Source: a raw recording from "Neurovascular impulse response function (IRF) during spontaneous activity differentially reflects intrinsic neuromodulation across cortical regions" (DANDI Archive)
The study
The authors use widefield imaging of dorsal cortex in awake, head-fixed mice to ask how spontaneous neuronal activity, blood changes and release of neuromodulators relate across arousal states. Single cells are not resolved.

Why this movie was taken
It is one of many resting-state recordings, without stimulus, and was not chosen for what it shows. The female Thy1-jRGECO1a mouse has EEG electrodes and windows over both hemispheres, anterior up (the picture may be rotated or mirrored). Left: population neuronal calcium (jRGECO1a). Middle: norepinephrine (GRAB-NE). Right: total haemoglobin, i.e. blood volume. All show the same field as change from each pixel's clip median; brighter is more. Ranges: calcium -7.3 to +11.1% dF/F, GRAB -3.3 to +3.0% dF/F, haemoglobin -2.0 to +4.2 uM. The clip lasts 54 s (181 frames, 0.3 s apart); in the middle and right panels every other frame is interpolated. Fluorescence was corrected for haemoglobin absorption, but vessel artefacts can remain; motion and bleaching were not corrected for this clip. Black is outside the mask; no spatial scale. Pupil, whisking and body movement were recorded separately; pupil diameter was 27-35% of eye diameter in the first 12 s and 23-24% in the last 10 s.

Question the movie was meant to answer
How do spontaneous calcium, norepinephrine and blood volume vary over time and across cortex, and does the coupling between calcium and blood volume depend on neuromodulation?

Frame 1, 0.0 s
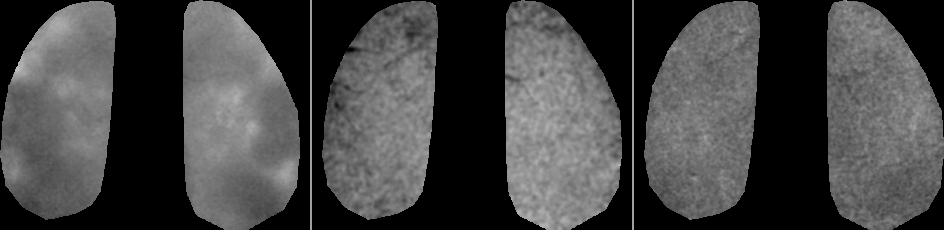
Three linked parts of the dorsal cortex are being followed in this awake mouse. Thy1-driven jRGECO1a reports pooled calcium, mainly from excitatory pyramidal neurons and their processes. GRAB-NE reports extracellular norepinephrine, which comes from the widely branching axons of the locus coeruleus. Total haemoglobin reports how much blood the vessels hold. In other work, local activity dilates arterioles and raises blood volume about a second or two later, whereas norepinephrine can constrict vessels and also changes neuronal excitability. The recording asks whether this coupling shifts as arousal drifts without a stimulus.

At the start, neuronal activity is patchy: calcium is raised in clusters in the middle of both hemispheres, at their posterolateral edges and along both anterolateral margins. The roughly mirrored pattern fits callosal or shared thalamic drive, though the match is imperfect. The GRAB-NE signal is at or below its clip median, not raised: near the median over most of one hemisphere, but more than 1% below it along the anterior and lateral cortex of the other. The dark branching lines follow surface vessels and are probably residual artefact rather than local loss of transmitter. Blood volume is nearly uniform, about 0.6 uM above its median, and does not yet mirror the calcium patches, perhaps because vessels lag. The pupil record suggests somewhat higher arousal now than at the end, but one frame cannot establish coupling.

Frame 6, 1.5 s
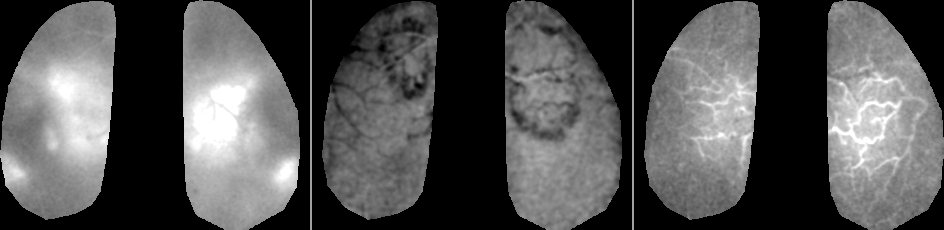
Neurons in medial-central cortex fire in a strong bilateral burst, and the local vessels follow. Calcium surges there by 0.6 s, reaching the top of the displayed range first in one hemisphere; the other side dips slightly, then peaks at 1.2 s after activity spreads anteriorly, and both are beginning to recede by 1.5 s. The posterolateral patches join by 0.9 s while the lateral cortex between stays near baseline, so this is regional recruitment, probably through callosal or thalamic links. The mouse was moving: the first two seconds have one of the highest body-movement readings of the clip, so this is plausibly sensorimotor activity.

Branching surface vessels over the active zones gain blood between 0.6 and 1.2 s, first on the stronger side, and keep filling as calcium falls. This fits neurovascular coupling: arterioles probably dilate as neurons and astrocytes release vasodilators.

Norepinephrine shows no matching surge; the GRAB-NE signal rises slightly at 0.6 s and then falls by about 0.75 percentage points. Dark rings appear in it as blood rises, but they do not outline the neuronal activity: one lies largely anterior to its active zone. With the vessel-shaped lines, they are probably imperfect haemoglobin correction, so they are weak evidence for local transmitter change.

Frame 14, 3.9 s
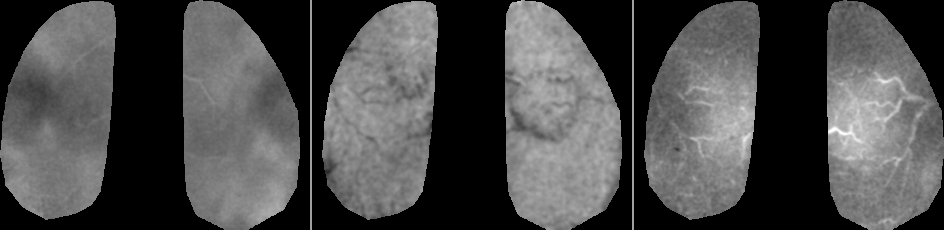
The burst ends, and the blood response it recruited has peaked and is now draining. Medial-central neurons in both hemispheres stay 4-7% above baseline until 3.3 s, with the posterolateral patches still active beside them, then switch off within about 0.6 s and are near baseline by 3.9 s. The burst therefore tails off over nearly two seconds rather than stopping with its peak. Lateral cortex on both sides then falls below its usual level, perhaps through inhibition or reduced shared input.

Blood volume spreads from the branching surface vessels into a diffuse glow by 1.8 s, probably as smaller vessels within the tissue fill, and stays high to about 2.4 s. It therefore peaks roughly a second after calcium and covers more of the hemisphere where the burst was stronger, as expected for neurovascular coupling. A residual rise, clearest in vessels on that side, outlasts the calcium signal.

GRAB-NE is lowest at 2.4 s, about 1.8% and 1.1% below median in the two hemispheres, then recovers broadly by 3.6 s to about one percentage point above its 1.5 s level. Because the dip tracks the blood response, absorption error probably contributes; the recovery could include norepinephrine release, which might hasten vessel constriction, but this is unproven.

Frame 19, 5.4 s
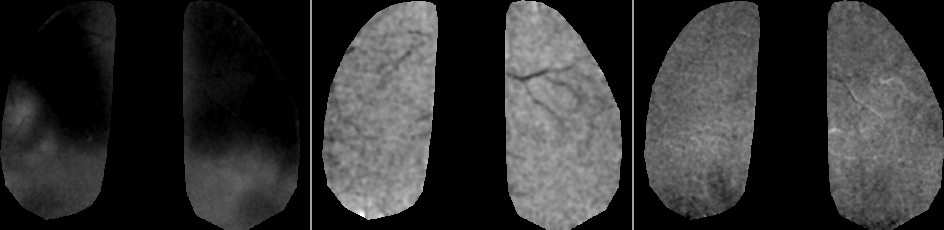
Anterior and central cortex goes quiet in both hemispheres over about 0.6 s. The lateral calcium dip proves brief: neurons there fire at 4.2 s, with a lateral patch lingering at 4.5 s. Calcium then drops first in lateral and anterolateral cortex at 4.8 s and spreads medially by 5.1 s; by 5.4 s it is more than 4% below baseline over about two thirds of the field, while posterior cortex and one lateral patch stay higher. This resembles a regional down-state, probably from synchronized loss of recurrent excitation or thalamic drive. The blood change is too small and differently shaped to explain it readily.

GRAB-NE jumps by about 1.3 percentage points in both hemispheres at 4.8 s and is back to its starting level 0.6 s later. The jump is broad and even, as locus coeruleus release should be, but it rests on one sample, coincides with the blood minimum, and the GRAB mutant that should not respond to norepinephrine makes steps of this size in another mouse. Whether norepinephrine was released here, let alone helped to trigger the silence, is unproven.

Blood volume falls to a minimum near 4.8 s, completing the earlier response. The slight rise afterwards, including one newly visible vessel, may follow the lateral firing or reflect small vessel movement.

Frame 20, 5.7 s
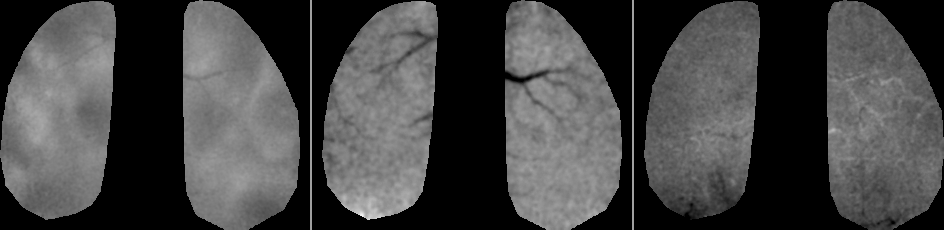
Neurons across anterior and central cortex end their silence together: within 0.3 s calcium climbs from far below baseline to near or slightly above it in both hemispheres. The silence was therefore a brief pause, resembling the OFF phases described in quiet wakefulness. Synchronized return of recurrent or thalamic excitation probably ended it. The rebound is a restart rather than a burst like the first one: calcium is patchy and moderate, with a slightly raised anteromedial zone and lateral bands. A fast artefact confined to the calcium channel remains possible, since interpolation limits the comparison with the other signals.

Norepinephrine stays broadly steady, so no abrupt new release accompanies the restart. Surface vessels in one hemisphere gain haemoglobin signal while the matching GRAB-NE lines deepen; vessel widening or slight movement could cause both. Posterior blood volume falls as GRAB-NE brightens at one posterior edge, which favours absorption error over local release. Any vascular response to the pause and restart would be expected about a second later.

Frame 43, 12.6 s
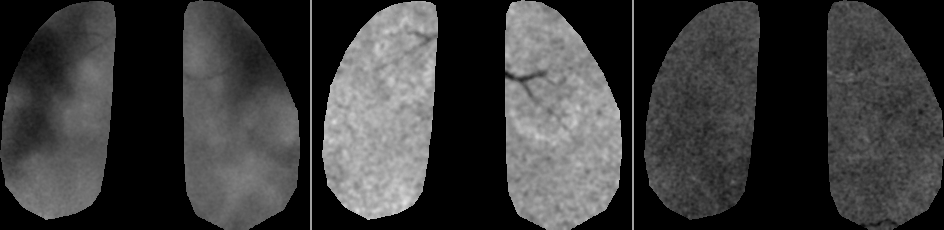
Anterolateral cortex has fallen quiet in both hemispheres, a second pause with a different footprint: medial and posterior neurons stay nearer baseline, and lateral neurons are down mainly on one side. Before it, activity moved between mirrored regions. Posterolateral neurons fired strongly at 6.0-6.6 s, joined by medial-central ones; both fired weakly around 8.1 and 10.2 s, and anterolateral and lateral clusters followed at 11.1-11.4 s. Much of that last active territory is about 5% below baseline by 12.6 s, which fits a burst followed by a down-state, probably through inhibition, adaptation or lost shared drive.

Blood volume rises by 6.6 s, most over medial-central cortex, about a second after the restart and while the posterolateral neurons fire. It rises again by 10.8 s after the 10.2 s firing, then drains across the field through the 11.4 s burst and is low nearly everywhere at 12.6 s. That shared drainage hides any local filling.

GRAB-NE spikes to 1.7% above median at 7.8 s and is back near it 0.6 s later, as blood dips and recovers. This is too brief to read as a clear norepinephrine pulse; absorption error or movement probably contributes. Surface vessels also invert between the two signals at 10.2 and 11.4 s. The slower GRAB-NE rise after 11.4 s could include release, but its link to the pause is only an association.

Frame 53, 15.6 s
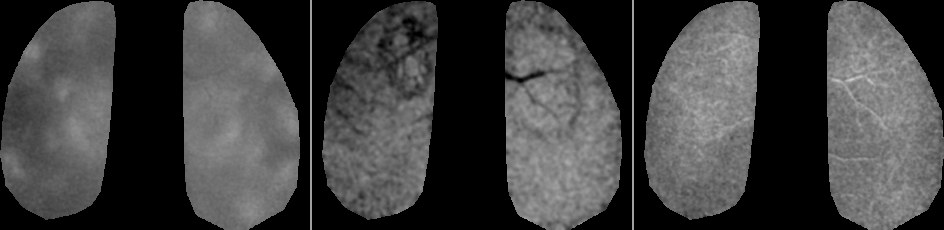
The anterolateral pause deepens at first, then lateral neurons fire in alternating hemispheres, while blood refills both sides and the norepinephrine signal falls. Anterolateral calcium is still 4-7% below baseline to 13.8 s. Lateral neurons fire in one hemisphere at 13.5 s, mainly in the other at 13.8 s, and in the first again at 14.1 s, each time with a much weaker counterpart. Both anterolateral margins then burst together at 14.7 s, falling 2-3% below baseline within 0.3 s. One lateral patch fires at 15.3 s while its counterpart is low, and most activity is near baseline by 15.6 s. This supports a burst-then-silence cycle, probably recurrent or thalamocortical excitation followed by inhibition; the alternation argues against drive that is always shared by the hemispheres.

Blood volume climbs steadily from 13.2 s to about 1 uM above median at 15.6 s and is far more symmetric than the firing. Local coupling may contribute, but the even rise suggests a shared influence such as blood pressure, breathing or vessel tone.

GRAB-NE peaks near 13.2 s and then declines by almost two percentage points, so easing noradrenergic constriction is possible. The decline is strongest anteriorly in one hemisphere, where patches bright at 13.2 s turn dark beside vessels, so absorption error or movement probably exaggerates it. The main surface branch opposite switches from dark to bright in haemoglobin between 15.0 and 15.6 s, through late filling or slight movement.

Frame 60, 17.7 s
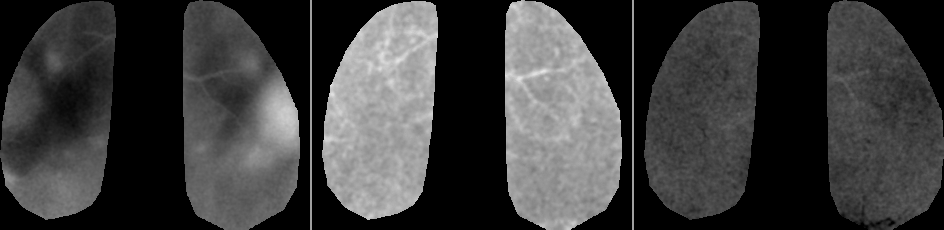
Cortical neurons repeat the burst-then-silence cycle, but blood drains across the whole field and no local filling stands out. Medial-central and posterolateral neurons in both hemispheres fire together at 16.2 s, lateral and anterolateral neurons join at 16.5 s, and most of that activity is gone by 16.8 s. Central calcium then drops well below baseline by 17.4 s, more deeply in one hemisphere, and anterior calcium follows, while posterior cortex is largely spared. At 17.7 s the lateral cortex of the other hemisphere fires strongly with little counterpart, so silence and local excitation coexist, probably through differing thalamic or recurrent drive.

Blood volume is already falling by 16.8 s and is low across both hemispheres by 17.7 s. The burst was moderate, about 4-5%, and the vessels were still full from the previous refilling, so a weak local response could be lost in this shared drainage; it does not show that coupling failed.

GRAB-NE rises broadly, mainly from 17.1 s. A locus coeruleus pulse could sustain constriction, but the visible order, blurred by interpolation, does not show that it started the fall. Surface vessels switch from dark to bright in GRAB-NE and also appear in calcium, so absorption error or movement must inflate part of the rise.

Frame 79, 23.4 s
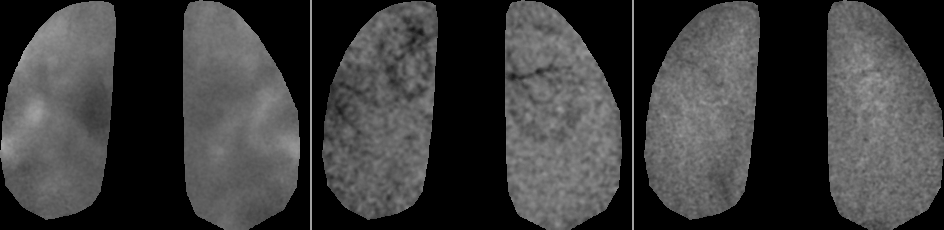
Neurons again cycle between bursts and pauses, and one burst recruits a blood response in the cortex that fired. After a partial recovery at 18.0 s, calcium is low at 18.3-18.9 s, deepest in central cortex of one hemisphere. Medial-central neurons on both sides then fire strongly with posterolateral patches at 19.5-19.8 s. This is the period of greatest body movement in the clip, so the burst is plausibly sensorimotor. By 20.4 s anterolateral calcium is low, while blood has risen about 1 uM over medial-central cortex, roughly twice the gain in most other regions, as expected of neurovascular coupling. GRAB-NE is fairly high then, so a raised signal does not simply abolish coupling.

The gain is brief: blood is low across the field by 21.0 s, most deeply in anterolateral and lateral cortex of one hemisphere, while GRAB-NE climbs to a peak near 22.2 s. Norepinephrine released with the movement could do this, but the brightening lies along vessels and fixed rings, implicating absorption error or movement.

Anterolateral neurons pause from 21.6 to 22.2 s as lateral cortex fires in alternating hemispheres, then fire almost unilaterally at 22.5 s. By 23.4 s blood has nevertheless risen evenly on both sides and GRAB-NE has fallen by over two percentage points. The symmetry favours a shared vascular influence; reduced noradrenergic tone is one candidate, not an observation.

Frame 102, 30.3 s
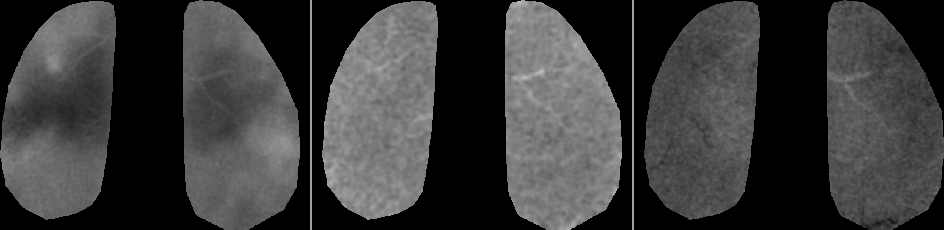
Cortical neurons keep cycling between lateral bursts, medial-central bursts and pauses, while the norepinephrine signal rises and falls repeatedly rather than staying high. Lateral and anterolateral neurons fire strongly in both hemispheres at 24.0-24.3 s, then in only one at 24.9 s. Anterolateral margins burst at 27.0 s, about twice as strongly on one side, spread laterally at 27.3 s and are below baseline by 27.9 s, when mirrored oblique bands are active instead. Medial-central, anterolateral and posterolateral neurons fire together at 29.7 s, during renewed body movement, and by 30.3 s a central pause spans both hemispheres and spares posterior cortex.

GRAB-NE recovers from its low at 23.4 s and makes brief, even peaks at 25.2, 27.0 and 28.8 s, returning to about its median between them and by 29.4 s. Sustained locus coeruleus output is therefore not shown.

Blood volume drops by about 0.75 uM between 24.0 and 24.6 s, right through the bilateral burst and with little GRAB-NE change; so fast and broad a fall suggests breathing, pressure or movement more than arteriole tone. Local coupling shows against this background: after 27.0 s, anterolateral cortex on the stronger side fills relative to the rest. Blood then rises broadly to 29.4 s, partly together with GRAB-NE, so simple opposition does not hold. Surface vessels appear in all three signals at 30.3 s, pointing to slight movement.

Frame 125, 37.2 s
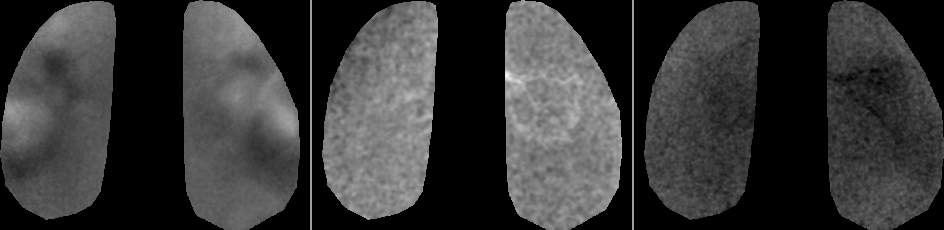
Lateral and anterolateral neurons fire a series of strong bilateral bursts, while blood volume stays low across the field. Anterolateral neurons of one hemisphere fire at 31.5 s, and 0.3 s later anterior and central cortex on both sides pauses, sparing posterior cortex. Lateral neurons then burst in both hemispheres at 33.0-33.3 s, in one alone at 33.9 s, and in both again at 36.0 s. That last burst moves to the anterolateral margins at 36.3 s and returns there intensely at 36.9 s before fading by 37.2 s. Mirrored drive is probably callosal or shared thalamic; the one-sided bursts show that either hemisphere can also fire without the other.

Blood drops by about 1 uM between 35.4 and 36.0 s, before the new burst could have driven it, and remains low to 37.2 s. Within that low field, active cortex does better: lateral cortex after the 33.0 s burst, and one anterolateral margin by 37.2 s, hold more blood than the field average. A shared fall is therefore masking local filling rather than replacing it.

GRAB-NE peaks broadly at 31.8-32.4 s, then drops to slightly below its median by 33.0 s. Blood falls while GRAB-NE is nearly flat at 33.0-34.2 s, so absorption error alone does not link the two. Slow noradrenergic constriction remains possible. The bright lines and ring beside blood-poor vessels remain suspect as artefact.

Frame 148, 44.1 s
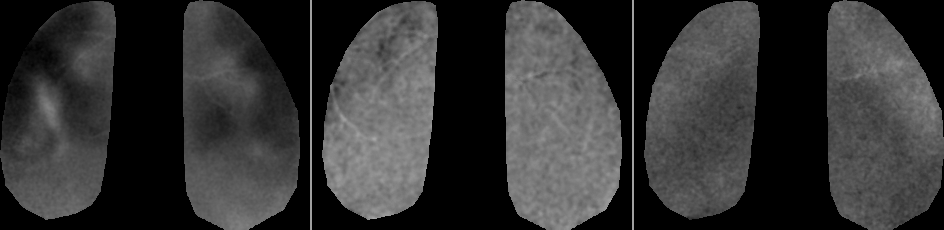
Anterolateral and lateral neurons fire repeated strong bilateral bursts, and the cortex around them gains blood. The anterolateral margins burst again at 37.5 s and lateral cortex at 37.8-38.1 s. After that activity fades, a small focus appears mainly in one hemisphere at 39.6 s. By 40.8 s mirrored anterolateral foci are intensely active and stay so to 41.4 s; a second, broad anterolateral and lateral burst follows in both hemispheres at 42.3-42.6 s. Both probably use callosal or shared thalamic drive. Most activity is gone by 42.9 s, and by 44.1 s anterior, central and lateral neurons are in a deep pause that spares posterior cortex.

The vessels follow with a clear local response. Blood is raised anterolaterally by 37.8-38.4 s, after the 36.9 and 37.5 s bursts. After 40.8 s it starts to rise around both foci within about a second, is clearly raised by 42.0 s and peaks near 43.2 s, when a response to the second burst has probably added to it, while medial-central cortex stays blood-poor.

GRAB-NE is close to its median at 40.8 s, so it gives no evidence that constriction delayed this filling. Its deep anterior dip at 42.6-43.2 s overlaps blood-rich cortex and vessels, favouring absorption error. The final pause occurs without a GRAB-NE peak, which weakens the link between the two.

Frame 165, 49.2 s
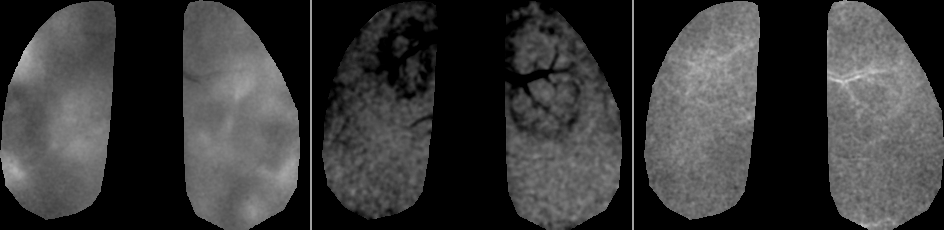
Lateral neurons climb out of the pause and fire repeated bursts, after which blood refills both hemispheres. Lateral neurons fire by 44.4 s and strongly on both sides at 44.7 s while anterolateral cortex stays deeply silent; by 45.0 s only one side still fires, so loss of drive is regional. At 45.3 s the pattern flips: both anterolateral margins burst just as lateral cortex falls quiet, as rebound after silence might produce. Mirrored anterolateral bands follow at 46.8 s, one lateral cortex alone at 47.7 s, then lateral foci on both sides at 48.3 s, and by 49.2 s weaker activity is medial-central and posterolateral.

Blood volume is low at 45.0 s, recovers briefly by 46.2 s, falls again to 47.4 s despite the 46.8 s burst, then rises broadly by 49.2 s. Delayed dilation may contribute, but the last rise is not centred on the lateral foci, so a shared vascular influence is likely.

GRAB-NE stays below its median throughout, as expected if arousal is low with the small pupil, though uncorrected bleaching could also lower it. It collapses from 48.0 to 49.2 s, to its lowest level of the clip so far. Falling norepinephrine could relax vessels, but the deepest loss traces blood-filled anterior vessels and fixed rings, so absorption error or movement must exaggerate it.

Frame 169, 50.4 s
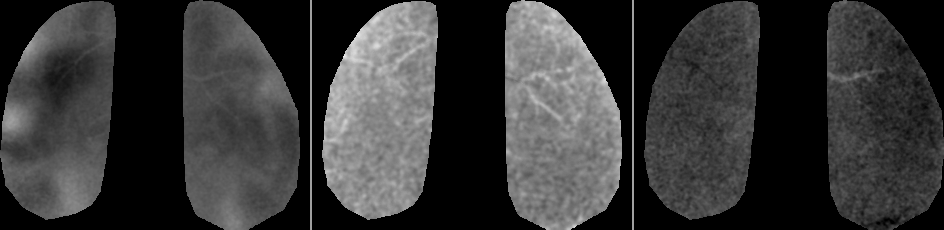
Norepinephrine signal rebounds across both hemispheres, then blood drains, while lateral neurons keep firing. After a lull at 49.5 s, lateral neurons fire in one hemisphere at 49.8 s, then on both sides at 50.1 s, when the other side is stronger. By 50.4 s only one lateral focus remains strong, beside an anterior-central pause in the same hemisphere. The counterpart is much weaker, so local inhibition or lost recurrent drive is more likely than a purely global shutdown.

GRAB-NE has largely recovered by 49.8 s, having risen almost 1.5 percentage points in 0.6 s, whereas most of the blood loss, more than 1 uM, follows by 50.4 s. A locus coeruleus pulse that constricts vessels would fit this order, but so large a loss in 0.6 s is fast for constriction, and interpolation blurs the order. The recovery is greatest where the anterior vessel-shaped deficit was, and those lines turn from dark to bright, so absorption error or movement accounts for much of it. A mutant sensor intended not to respond to norepinephrine makes nearly as large steps in another mouse, so this rebound cannot be taken as release. One large surface branch stays haemoglobin-rich as the surrounding tissue drains.

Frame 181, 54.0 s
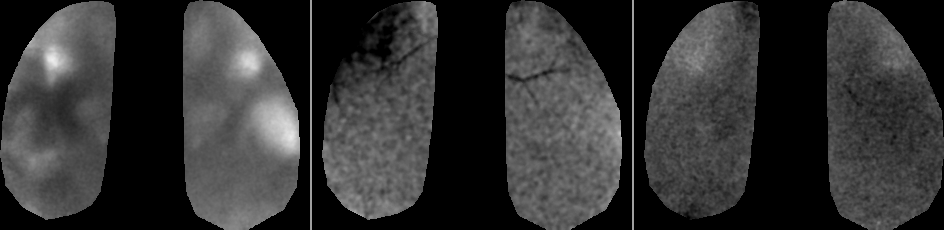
Anterolateral neurons fire repeated bilateral bursts, and the blood gain is local, giving some of the clearest regional neurovascular coupling in the clip. Medial-central and posterolateral neurons fire weakly at 51.0 s and are mostly quiet by 51.6 s. An anterolateral focus appears in one hemisphere then; its counterpart overtakes it at 52.8 s, both are equal at 53.1 s, and the counterpart alone continues to 53.4 s. Both switch off at 53.7 s and are strongly active again at 54.0 s, probably through callosal or shared thalamic drive. Lateral cortex is deeply quiet on both sides at 53.1-53.4 s but bursts by 54.0 s only on the side that led, so a local pause can end in rebound firing on one side alone.

Blood volume is low everywhere at 52.8 s, then rises around both foci by 54.0 s, by about 1.8 uM on the side with the stronger 52.8 s burst and 1.3 uM opposite, while medial-central and posterior cortex stays blood-poor. GRAB-NE is near its median at 52.8 s and falls broadly afterwards; easing constriction may help, but cannot alone explain such focal filling. Its deepest anterior loss largely overlaps blood-rich cortex and vessels, so absorption error probably exaggerates it.

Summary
Cortical excitatory neurons fire in patches linked by callosal and probably thalamic inputs; locus coeruleus axons supply norepinephrine diffusely, and vessels can respond to both. Medial-central neurons burst bilaterally at 0.6-1.2 s, and blood volume peaked about a second later (1.8-2.4 s). Anterior and central cortex then fell silent at 5.4 s and restarted within 0.3 s. Burst-and-pause cycles recurred throughout, and pauses usually spared posterior cortex (17.7, 31.8, 45.0 s). The largest medial-central and posterolateral bursts (0.6, 19.5 s, and 29.7 s more weakly) came in periods of strong body movement. Strong lateral and anterolateral bursts (24.0, 27.0, 36.0-37.5, 40.8-42.6, 44.7, 52.8 s) did not track movement.

GRAB-NE swung broadly, often within 0.6-1.2 s (peaks at 4.8, 7.8, 18.0, 22.2 s), and was lower on average after about 36 s. Most blood-volume change, about three quarters of its variance, was shared by the whole field. Under that shared drift, cortex that fired filled locally about a second later, most clearly at 1.8-2.4, 20.4, 42.0-43.2 and 54.0 s.

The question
The movie answers this partly. Calcium is fast and regional; GRAB-NE and blood volume are mostly broad. With the field average removed, local calcium leads local blood volume by 0.6-1.2 s in both halves of the clip (correlation 0.4-0.5, against at most about 0.15 by chance), and a second recording of this mouse agrees. Bursts followed by low blood (12.6, 17.7, 24.6 s) therefore mostly show shared drainage, not failed coupling. Local coupling was similar whether GRAB-NE was high or low, so dependence on norepinephrine is not shown. GRAB-NE rose about 2 s after body movement while blood fell, as arousal-driven release and constriction would predict. But in another mouse a mutant GRAB sensor, designed not to respond to norepinephrine, makes steps nearly as large and also follows movement. Vessels and fixed rings invert with blood volume as well, and in widefield and two-photon imaging blood alone can mimic sensor signals (PMC12119086). The slow decline in GRAB-NE parallels the pupil, but uncorrected bleaching could do the same. One clip without manipulation cannot separate norepinephrine from arousal, breathing or movement.

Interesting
1. Posterior cortex often stays nearer baseline while anterior and central neurons pause (17.7, 31.8, 45.0 s). Regional down-states could reflect separate thalamic drive. I am fairly confident of the pattern, less of the mechanism. Laminar recordings with EEG, plus regional thalamic silencing, would test it.

2. Asymmetric firing can precede nearly symmetric blood changes (14.1-15.6, 22.5-23.4 s), and blood can fall by 0.7-1 uM across the field within 0.6 s (24.6, 36.0 s). A shared influence outweighs local demand; the speed suggests breathing, systemic pressure or movement more than noradrenergic tone. My confidence is moderate. Recording blood pressure and respiration while locally blocking adrenergic receptors in one hemisphere would separate these causes.

3. Mirrored anterolateral and lateral foci often fire unequally, and the stronger side can change within 0.3 s (13.5-14.1, 49.8-50.1 s). Callosal excitation with local inhibition could explain this; callosal fibres support interhemispheric correlation mainly in quiet wakefulness (PMC8253780). Unequal thalamic input is the alternative. I am confident of the asymmetry but unsure of the cause. Silencing callosal axons and aligning bursts to whisking and body movement would test it.

